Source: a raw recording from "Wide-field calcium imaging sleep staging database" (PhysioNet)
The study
A collection of GCaMP recordings from 12 mice at 16.81 Hz, in 10 s epochs scored by the authors as wake, NREM, REM or artefact. It was made as a database for sleep staging from wide-field calcium imaging.

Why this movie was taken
It is one minute of one recording among many, from mouse Ms4, picked to include a change of state if there was one, not for what it shows; it may be uneventful. Live wide-field view of the whole dorsal cortex; the front appears to be up. GCaMP reports calcium; single cells are not resolved. Authors' scores: 0-20 s awake, 20-30 s NREM, 30-40 s awake, 40-50 s NREM, 50-60 s awake. No stimulus is mentioned. Mid-grey is baseline, white +0.9%, black -0.9%; outside the brain is black. One contrast throughout. The whole-brain mean appears to have been removed, so shared slow waves are hidden and regions can look opposed. There are 504 frames over 60 s (about 0.12 s apart), each the mean of 2, enlarged 4-fold. Scale not recorded.

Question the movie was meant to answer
Does the pattern of cortical calcium signal differ between epochs scored awake and NREM, and if so where and how?

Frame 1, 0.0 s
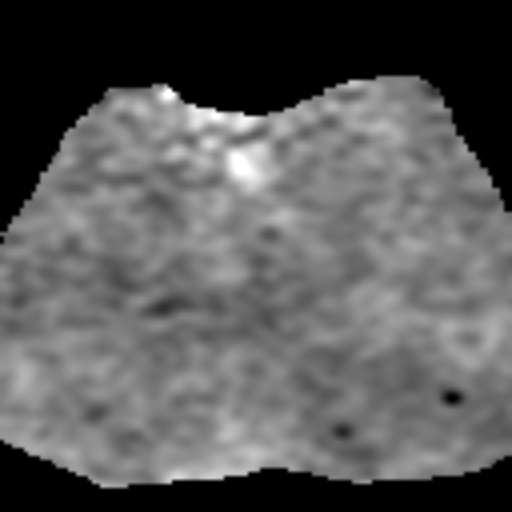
The dorsal cortex of this mouse is a sheet of two hemispheres, with frontal and motor areas toward the nose, somatosensory areas to the sides, retrosplenial cortex along the posterior midline and visual areas flanking it. When neurons spike, calcium enters through voltage-gated channels and binds GCaMP, so each point reports the pooled activity of many cell bodies and processes, probably mostly excitatory neurons. In other recordings, the waking thalamus and neuromodulators such as acetylcholine and noradrenaline keep cortical neurons depolarised, and activity stays regional and desynchronised. In NREM that drive falls, and large populations alternate between firing and silence as slow waves. The experiment asks whether this shift appears here, although subtracting the whole-brain mean leaves only differences between regions.

The mouse is scored awake, and most of its cortex sits near baseline in a fine, weak mottle with no broad wave or clear mirror-image pattern between hemispheres. Calcium is relatively high in a compact patch of frontal cortex near the midline and along the adjoining front edge. This could be local frontal or premotor activity, but a blood vessel or movement could also produce it. The small, sharp low spots at the back are too compact to suggest coordinated cortical activity.

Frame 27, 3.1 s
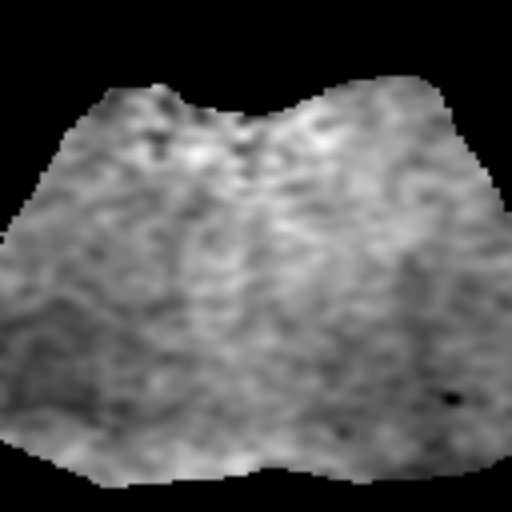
Frontal and motor cortex in one hemisphere becomes briefly more active than the rest of the dorsal cortex. Its GCaMP signal starts to rise by 1.3 s, peaks near 2.0 s as it reaches back toward somatosensory cortex, and falls by more than half by 2.5 s, with some frontal signal persisting. A rise and fall within little more than a second suits a burst of spiking better than the slower blood response. In an awake mouse it could accompany a movement, but behaviour is not shown.

Meanwhile, somatosensory or parietal cortex of the opposite hemisphere dips. Mean subtraction would lower all areas equally, so this focal dip probably reflects locally reduced firing, or an absorbing vessel. By 3.1 s a weaker pattern remains, with anterior and medial cortex higher than posterolateral cortex on both sides.

The frontal midline patch has broken into fine spots that change sign within half a second, which favours vessel or brain movement over local firing. The sharpest posterior low spot stays fixed, so it is probably structural.

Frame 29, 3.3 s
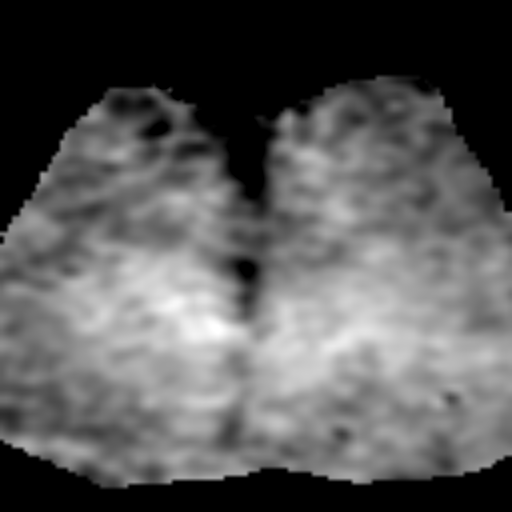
Medial parietal and adjoining retrosplenial cortex in both hemispheres become more active than frontal cortex within about 0.1 s, reversing the front-high pattern. GCaMP signal rises on both sides of the midline by 3.2 s and strengthens further by 3.3 s, most strongly beside the midline in one hemisphere. Near-simultaneous recruitment suggests shared thalamic or callosal input rather than a wave crossing from one side, though the frame rate could miss a short delay.

Over the same interval the anterior midline falls far below baseline, in a narrow strip that probably overlies the superior sagittal sinus. It holds no neurons, so this is not neuronal silencing. If the whole cortex fired together, subtracting the mean would push this non-participating strip down, so a larger shared burst may be hidden here. That inference needs a plain subtraction; similar mouse GCaMP work instead regresses the mean from each point [PMC5648115], which would affect the strip less. Brain movement or altered blood absorption could contribute, but blood volume usually changes more slowly. The epoch is scored awake, so this alone does not indicate NREM.

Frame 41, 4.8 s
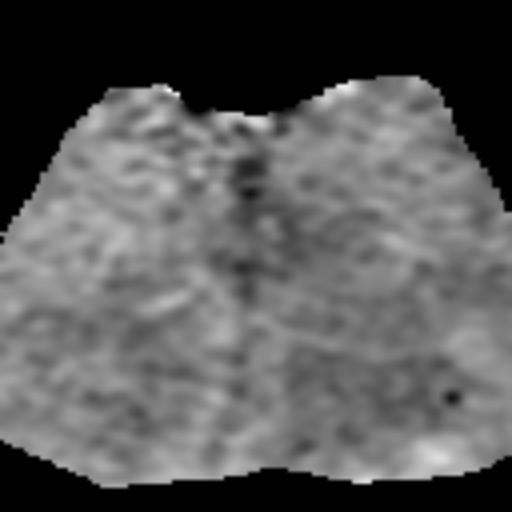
The shared burst in medial parietal and retrosplenial cortex ends within about a second, and the awake cortex returns to weak, regional activity. The GCaMP signal fades in place on both sides, still clear at 3.6 s and nearly gone by 4.1 s, with no front travelling into neighbouring areas. GCaMP releases calcium slowly, so the neurons probably stopped their extra firing before the signal finished falling. No second burst of similar size follows, so a repeating slow-wave rhythm is not evident here, though mean subtraction could hide a shared one.

By 4.8 s the hemispheres differ slightly: medial and visual cortex on one side sit lower, with a small high patch at that side's posterior edge. This could be local firing, but the contrast is weak and edge signals are unreliable.

The midline strip weakens as the burst fades, yet darkens again at 4.3 s without a visible parietal burst. That weakens my link between the strip and a hidden shared burst; vessel or brain movement remains equally plausible.

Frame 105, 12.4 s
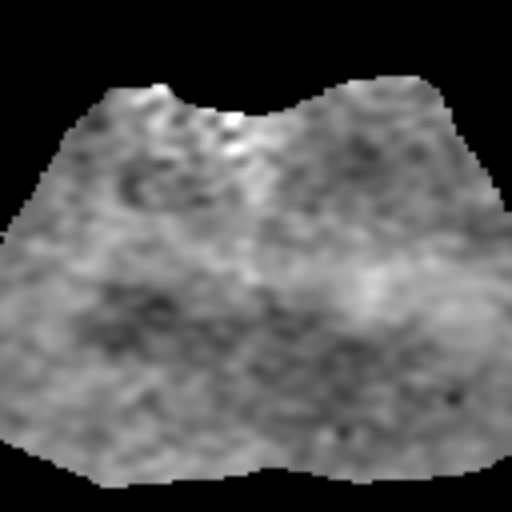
Frontal and motor cortex of both hemispheres becomes more active relative to posterior cortex, so the lull at 4.8 s was brief. From about 5.3 to 10.2 s GCaMP signal stays raised in roughly mirror-image frontal-motor areas, more in one hemisphere, over low parietal cortex. Callosal or shared thalamic input probably couples the two sides, perhaps during movement, but mean subtraction cannot separate frontal excitation from posterior quieting.

Visual cortex of the other hemisphere meanwhile fires brief pulses at 9.2, 10.4 and 12.2 s, each rising within a frame or two and over within about 0.4 s, only faintly matched on the opposite side. Population firing followed by silence could produce this, as in the slow waves other work reports in resting wakefulness as well as sleep [PMC5401891].

By 11.1 s lateral frontal signal has fallen, and by 12.4 s the higher band lies in central, probably somatosensory, cortex.

Thin, branching low lines across parietal cortex at 8.6 and 9.9 s look like vessels, so blood absorption probably adds to the posterior dip. The anterior midline turns high by 12.4 s without a clear frontal or parietal burst, further weakening its use as a sign of hidden shared firing. Awake cortex can therefore show broad bilateral patterns too.

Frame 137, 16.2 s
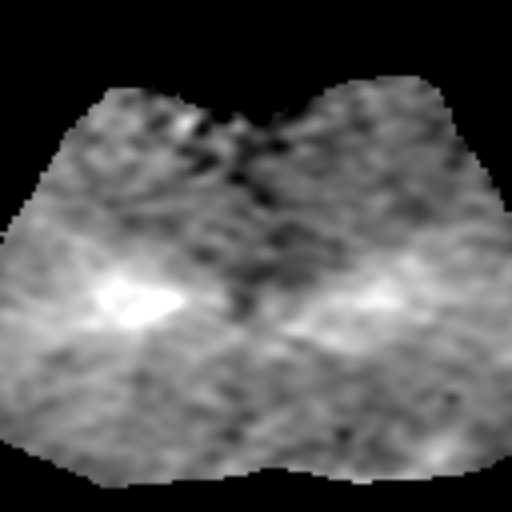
Matching areas of posterior somatosensory or parietal cortex in the two hemispheres swing from relative quiet to a strong burst. Their GCaMP signal is clearly low on both sides by 13.7 s; one side stays deeply low through 14.9 s while its partner partly recovers. Both are near baseline by 15.6 s, then rise together by 16.2 s, most strongly on the side that dipped deepest. Shared thalamic drive or callosal coupling probably recruits them, and lost drive could explain the quiet phase. The final rise within about 0.6 s suits neurons better than blood, though vessel absorption may deepen the longer dip. Drowsy silence then firing is one guess, but a single swing in an epoch scored awake does not establish NREM.

The anterior midline is high during the dip and low during the burst. I discounted it too far at 12.4 s: a high strip could mark a hidden shared lull, although movement remains possible.

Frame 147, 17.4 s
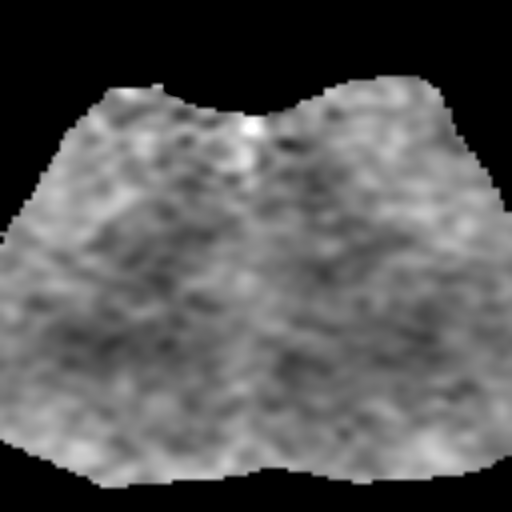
The burst in posterior somatosensory or parietal cortex ends within about a second, and the same areas of both hemispheres fall back into relative quiet. On the stronger side GCaMP signal fades unevenly: by 16.8 s the front of the active area has dropped, leaving a crescent along its rear edge that is nearly gone by 17.2 s. Either the front neurons stopped firing first or activity shifted slightly backward; the weaker side mostly fades in place. By 17.4 s a shallow low band crosses both sides, while lateral frontal and far posterior edges are relatively high.

The anterior midline turns from low to high between 16.6 and 17.1 s, and by 17.2 s a fainter high line continues backward along the midline. That fits a sinus without neurons standing out as surrounding cortex falls silent, so a shared lull is probably hidden, though vessel movement may add to it. Low, high, low over nearly 4 s is slower than typical NREM slow waves, and does not contradict the awake score.

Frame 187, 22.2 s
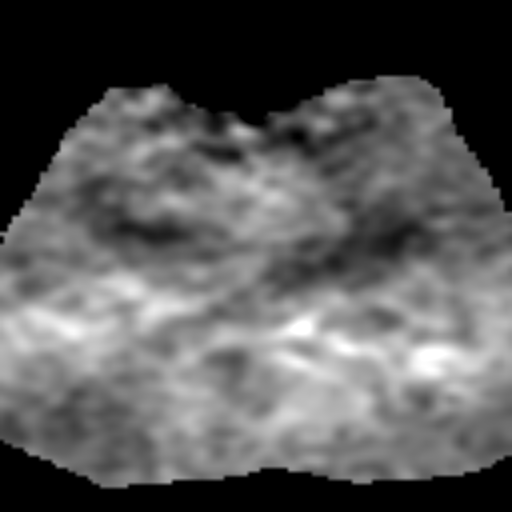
Posterior somatosensory and parietal cortex in both hemispheres goes through another deep lull, then becomes strongly active 2 s into the epoch scored NREM. GCaMP signal deepens to a bilateral low by 18.3 s and largely recovers by 19.0 s. A compact low patch persists or returns on one side at 19.8 and 20.6 s, across the scoring boundary, so the score change brings no abrupt change in pattern. Between 21.4 and 22.2 s the parietal band rises on both sides while a central, probably sensorimotor, band in front falls. Shared thalamic or callosal drive probably recruits the parietal areas, but mean subtraction may exaggerate the frontal fall.

The swing at 16.2 s was not isolated: these bursts are about 6 s apart and began during wake, so they are not specific to NREM, although faster slow waves could be missed or hidden. Thin, vessel-like lines low at 18.3 s lie close to high streaks at 22.2 s, so blood absorption or movement probably contributes. The anterior midline, high at 18.3 s, is largely low by 21.4 s, before the burst is visible, so it only loosely supports hidden shared activity.

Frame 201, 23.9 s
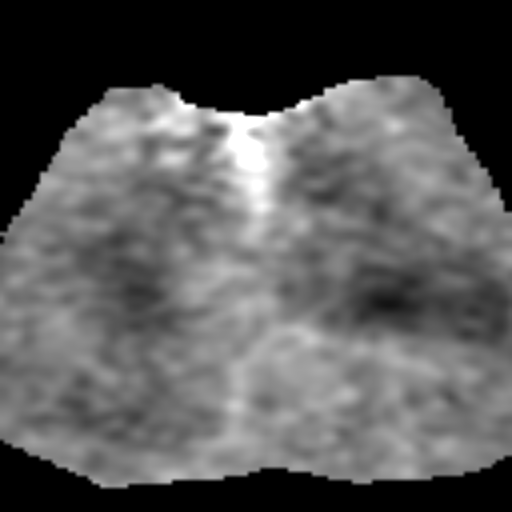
Visual cortex behind the parietal burst joins it in brief pulses rather than one smooth spread. GCaMP signal in medial visual cortex is high at 22.3 s, drops on one side by 22.6 s, and is high on both sides at 22.8 s, when retrosplenial cortex is also raised and frontal-motor cortex is low. A smaller matched pulse follows near 24.0 s. Spacings of about half a second lie in the delta range (1-4 Hz), so visual populations probably alternate between firing and silence, although breathing-related movement could add to it.

From 23.0 s the parietal signal weakens, leaving a mild posterior elevation. By 23.9 s frontal cortex has recovered, and the deepest low lies in somatosensory or parietal cortex on both sides, stronger on one. The parietal-to-visual order resembles delta waves that run from frontal to visuoparietal cortex under anaesthesia [PMC5648115], but pulses on a slower burst could look alike.

The midline becomes high as the burst fades, along nearly its full length by 23.3 s and most strongly in front by 23.9 s. A non-neuronal sinus would stand out this way during a hidden shared lull, though blood or movement could contribute. The awake burst at 16.2 s ended similarly, so this ending is not specific to NREM.

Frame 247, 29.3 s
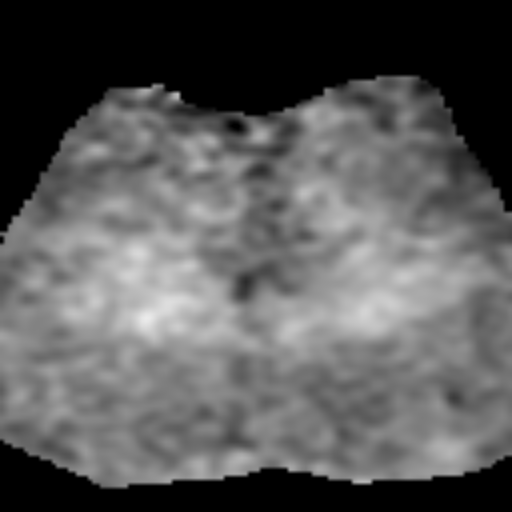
Lulls and bursts keep alternating in the two hemispheres through this NREM epoch, and visual cortex now pulses strongly on both sides. After the somatosensory-parietal lull at 24.8 s, GCaMP signal is high across visual cortex at 25.2 s, back to baseline at 25.3-25.4 s, and higher still at 25.6 s, with lateral frontal-motor cortex low; mean subtraction may exaggerate that opposition. Two matched pulses half a second apart fit a delta-range alternation of firing and silence, probably coupled by shared thalamic or callosal drive.

Parietal cortex then rises mildly on both sides from 26.0 to 26.8 s, after visual cortex, so recruitment here runs forward. Visual cortex dips on one side only.

A deep bilateral parietal lull follows at 27.6 s. Central cortex just in front rises by 28.4 s as the lull narrows, and somatosensory-parietal cortex is active by 29.3 s, hinting at front-to-back recruitment this time.

The anterior midline is high in the lull and low in the burst, as expected if shared activity is hidden. Visible bursts now come about 3-4 s apart, against roughly 6 s before, which may reflect deepening NREM, but few cycles are seen.

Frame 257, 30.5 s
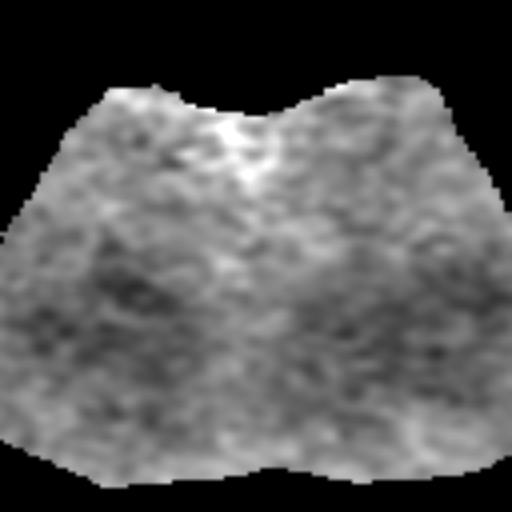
The parietal burst ends in both hemispheres within about 0.6 s, and a bilateral lull replaces it as scoring passes from NREM to wake at 30 s. GCaMP signal in the somatosensory-parietal band fades mostly in place, lingering longer on one side until 29.9 s. Lateral posterior cortex is already low there on the other side; both sides are low by 30.2 s, and the lull deepens and reaches forward into the formerly active band by 30.5 s. This apparent back-to-front quieting argues against a fixed front-to-back route. Cortex along the posterior midline stays near baseline.

Falling thalamic or cortical drive probably silences these areas together, though GCaMP decay and mean subtraction blur when firing stopped. The anterior midline turns from mostly low to high between 29.6 and 30.2 s, again fitting a hidden shared lull, although its shifting spots also suggest vessel movement. The cycle crosses the boundary without an abrupt change, so any arousal is not yet visible in this pattern.

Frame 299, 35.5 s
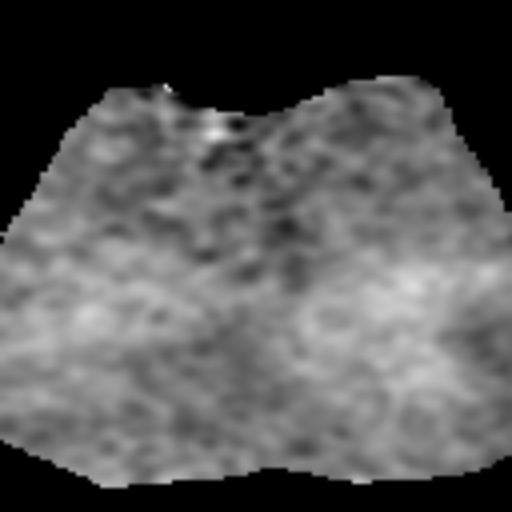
Frontal-motor cortex in both hemispheres becomes active while parietal cortex is still quiet, and visual and then parietal cortex become active some 3 s later in this wake-scored epoch. The lull sharpens by 31.4 s as paired central, probably sensorimotor, areas rise beside the midline; by 32.2 s raised GCaMP signal lies farther forward, stronger in one hemisphere. Shared thalamic or callosal drive probably couples the sides, perhaps with movement on waking. The sharpest parietal lows are probably deepened by vessels.

From 33.0 to 33.9 s the contrast is weak, resembling the early awake cortex. This could be desynchronisation after arousal, but it does not last: visual cortex pulses on both sides at 34.5 and 34.8 s, as it did in the NREM epoch, while parietal cortex is still low. Broad somatosensory-parietal cortex follows by 35.5 s, with frontal cortex low and one lateral patch still quiet. The return of delta-range pulses suggests the mouse is still drowsy, or that this rhythm also belongs to quiet wakefulness. The flat second separates the frontal from the parietal activity, so they are probably not one travelling wave.

The anterior midline is low at both bursts, again consistent with hidden shared activity. Parietal bursts at 29.3 and 35.5 s suggest a return to about 6 s spacing.

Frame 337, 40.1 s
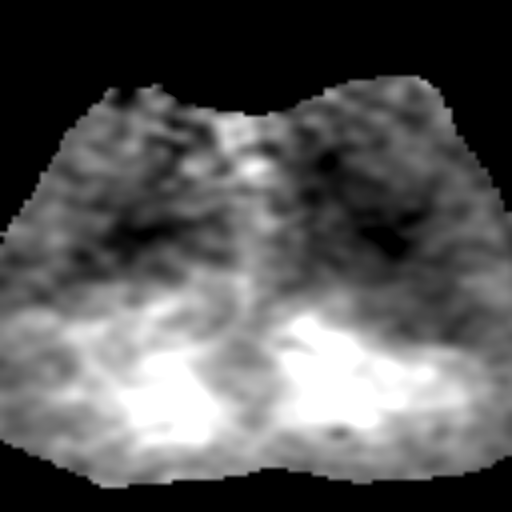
Visual and parietal cortex in both hemispheres enter the strongest visual burst so far while the mouse is still scored awake, and it is a train of pulses. The previous burst fades by 36.3 s, and the midline stands out along nearly its full length at 37.1 s, as in earlier presumed shared lulls. After a flat phase at 37.8 s, visual cortex pulses at 38.3 s, mainly on one side, then on both at 38.9, 39.6 and 40.1 s, each larger in at least one hemisphere. Somatosensory-parietal GCaMP signal rises more smoothly from 38.5 s and stays high near 39.3 s, while visual cortex dips between pulses.

Visual populations thus probably switch between firing and silence about twice a second, within the delta range (1-4 Hz), on a slower parietal elevation. Visual cortex is active from the start, so this burst does not simply travel backward from parietal cortex. Frontal-motor cortex is deeply low at 40.1 s, though mean subtraction exaggerates that contrast.

Waning arousal could let such rhythms form; they begin about 2 s before the NREM boundary, so state score and pattern do not switch together.

The anterior midline dips briefly at 38.9 s but is relatively high at 40.1 s, so it does not reliably indicate hidden shared activity.

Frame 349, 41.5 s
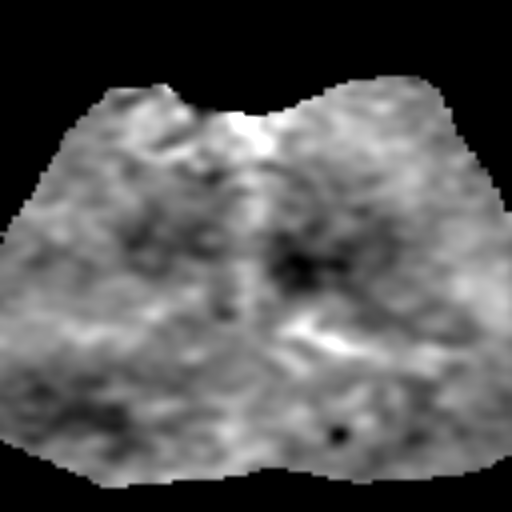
The visual-parietal pulse train does not simply end as the mouse enters the epoch scored NREM. Visual cortex falls in both hemispheres within about 0.2 s, fires again at 40.6 s, more strongly on one side, and weakly near 40.9 s, then fades by about 41.2 s. With the pulses since 38.3 s, this makes a short rhythm of about 2 Hz, closely matched between hemispheres, so populations there probably pause and fire again together, as in the delta-range (1-4 Hz) rhythm of NREM in other recordings. It spans the scoring boundary, and breathing-related movement could add to it. The 3-6 s spacings I gave earlier describe a slow envelope over these faster cycles.

The midline stands out along much of its length at 40.3 s and less behind the front at 40.6 s, which fits a brief hidden shared lull.

By 41.3 s a weak somatosensory-parietal band remains. By 41.5 s frontal cortex has recovered, while medial sensorimotor cortex on one side and lateral visual cortex on the other are low, so bilateral matching has loosened. Fixed parietal streaks outlast the burst and are probably vessels.

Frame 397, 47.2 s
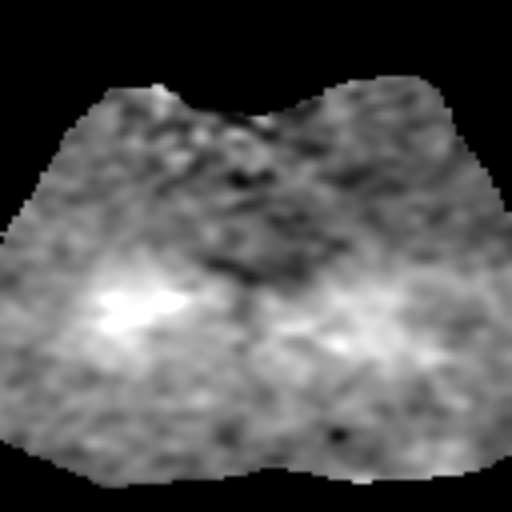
Somatosensory-parietal cortex in both hemispheres fires a strong burst at 47.2 s, after about 5 s in this NREM epoch without one. A bilateral parietal lull holds from about 42.1 to 45.7 s, with brief recoveries near 44.0 and 45.3 s. Frontal-motor GCaMP signal is high at 42.5 s, mainly in one hemisphere, and returns in short pulses at 43.1 and 43.5 s, while lateral somatosensory cortex on both sides is raised at 43-44.4 s. The burst then builds from about 46.4 s. It starts in posterolateral cortex of one hemisphere and reaches half-height there some 0.2 s before the other, which overtakes it by 47.2 s. Shared thalamic or callosal drive probably recruits both sides, with uneven local excitability.

Visual cortex pulses far more weakly than around 40 s, so the delta-range rhythm subsides while the mouse is still scored NREM. Lighter sleep is one explanation.

The anterior midline stays mostly high until 46.3 s and turns low with the burst, again fitting hidden shared activity. Several seconds is long for one slow-wave silence, so blood or movement may add to the lull.

The roughly 7 s gap since 40.1 s undercuts my suggestion at 29.3 s that shorter spacing marks deepening NREM.

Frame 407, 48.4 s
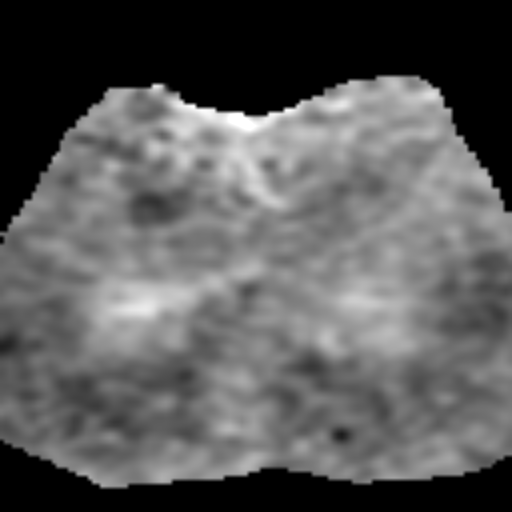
The somatosensory-parietal burst peaks in both hemispheres around 47.1-47.6 s, then subsides in place over most of a second, still within the NREM epoch. GCaMP signal stays strongest in the hemisphere that rose second, and a weak residue remains on both sides at 48.4 s, so local firing may be tapering or calcium clearing slowly. Visual cortex joins only weakly, up to 47.8 s, and turns low by 48.1 s while the somatosensory-parietal core is still raised; lateral cortex follows by 48.2 s. Unlike the bursts near 22.8 and 40.1 s, this one recruits no strong visual pulses, so posterior recruitment varies even between NREM-scored bursts.

The anterior midline is deeply low at 47.6 s and high in front by 48.4 s, again fitting a hidden shared burst giving way to a lull. The low zone spreads beyond a narrow sinus into medial motor cortex, so weaker local firing may contribute, while its branching edges suggest vessels. A single smooth rise and fall lasting over a second, with no repeat, differs from the half-second pulses of the visual train.

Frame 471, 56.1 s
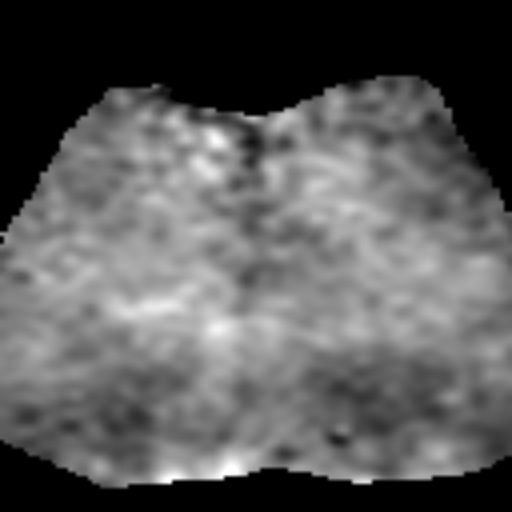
The cortex leaves the NREM-scored epoch with signs of arousal before wake scoring begins at 50 s. Near 48.5 s a small posterior spot turns from low to high between successive frames and stays high, as if the brain shifted abruptly, probably with a body movement. From then on visual cortex shows almost none of its earlier delta-range pulsing, as expected if arousal ends the alternation of firing and silence; in other head-fixed mice, delta activity returns quickly to its waking level on arousal from NREM [PMC7758068].

Somatosensory-parietal cortex stays weakly raised to 50.9 s, then fires a clear bilateral burst at 51.3-52.1 s, now scored awake, earlier and stronger in one hemisphere and without visual cortex. The posterior edge darkens just before, so movement may accompany it. The anterior midline turns low from 51.6 s, consistent with hidden shared activity.

Frontal-motor cortex is then strongly active from 53.6 to about 54.4 s, far more in one hemisphere, and its lateral edge is low by 56.1 s. Movement could drive this, or contaminate the edge. Visual cortex stays low on both sides from 52.2 s, while a brief parietal rise appears on both sides at 56.0 s.

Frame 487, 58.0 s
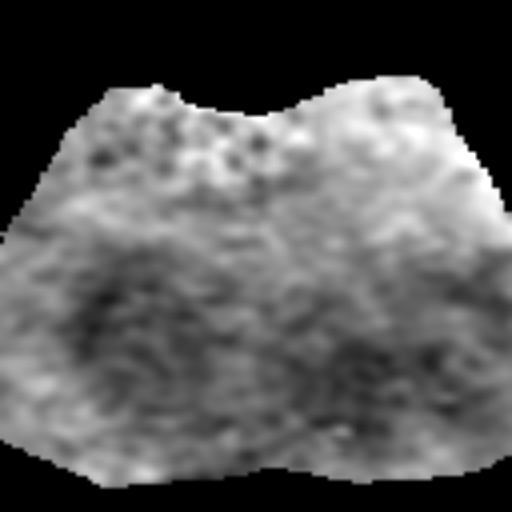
Frontal-motor cortex becomes active again in this wake-scored epoch while a lull spreads through posterior cortex. The pattern is weak at 56.4-56.7 s, with visual cortex still low mainly in one hemisphere. The low is clearer on both sides by 57.0 s, then deepens and extends forward into parietal and somatosensory cortex by 57.6-58.0 s, as posterolateral visual cortex on one side recovers. This resembles the back-to-front quieting at 30.5 s.

Frontal GCaMP signal rises on both sides by 57.4 s and is strongest by 58.0 s in the same hemisphere that led at 53.6 s. Repeated uneven recruitment could accompany movement, but behaviour is not shown and lateral-edge signal could include brain shift or blood. Mean subtraction also exaggerates the opposition between frontal and posterior areas.

Front-high, parietal-low patterns also occurred at 42.5 s in NREM, so this one does not identify wake. The anterior midline brightens at 57.0 s but then breaks into changing spots, giving little evidence of a hidden shared lull.

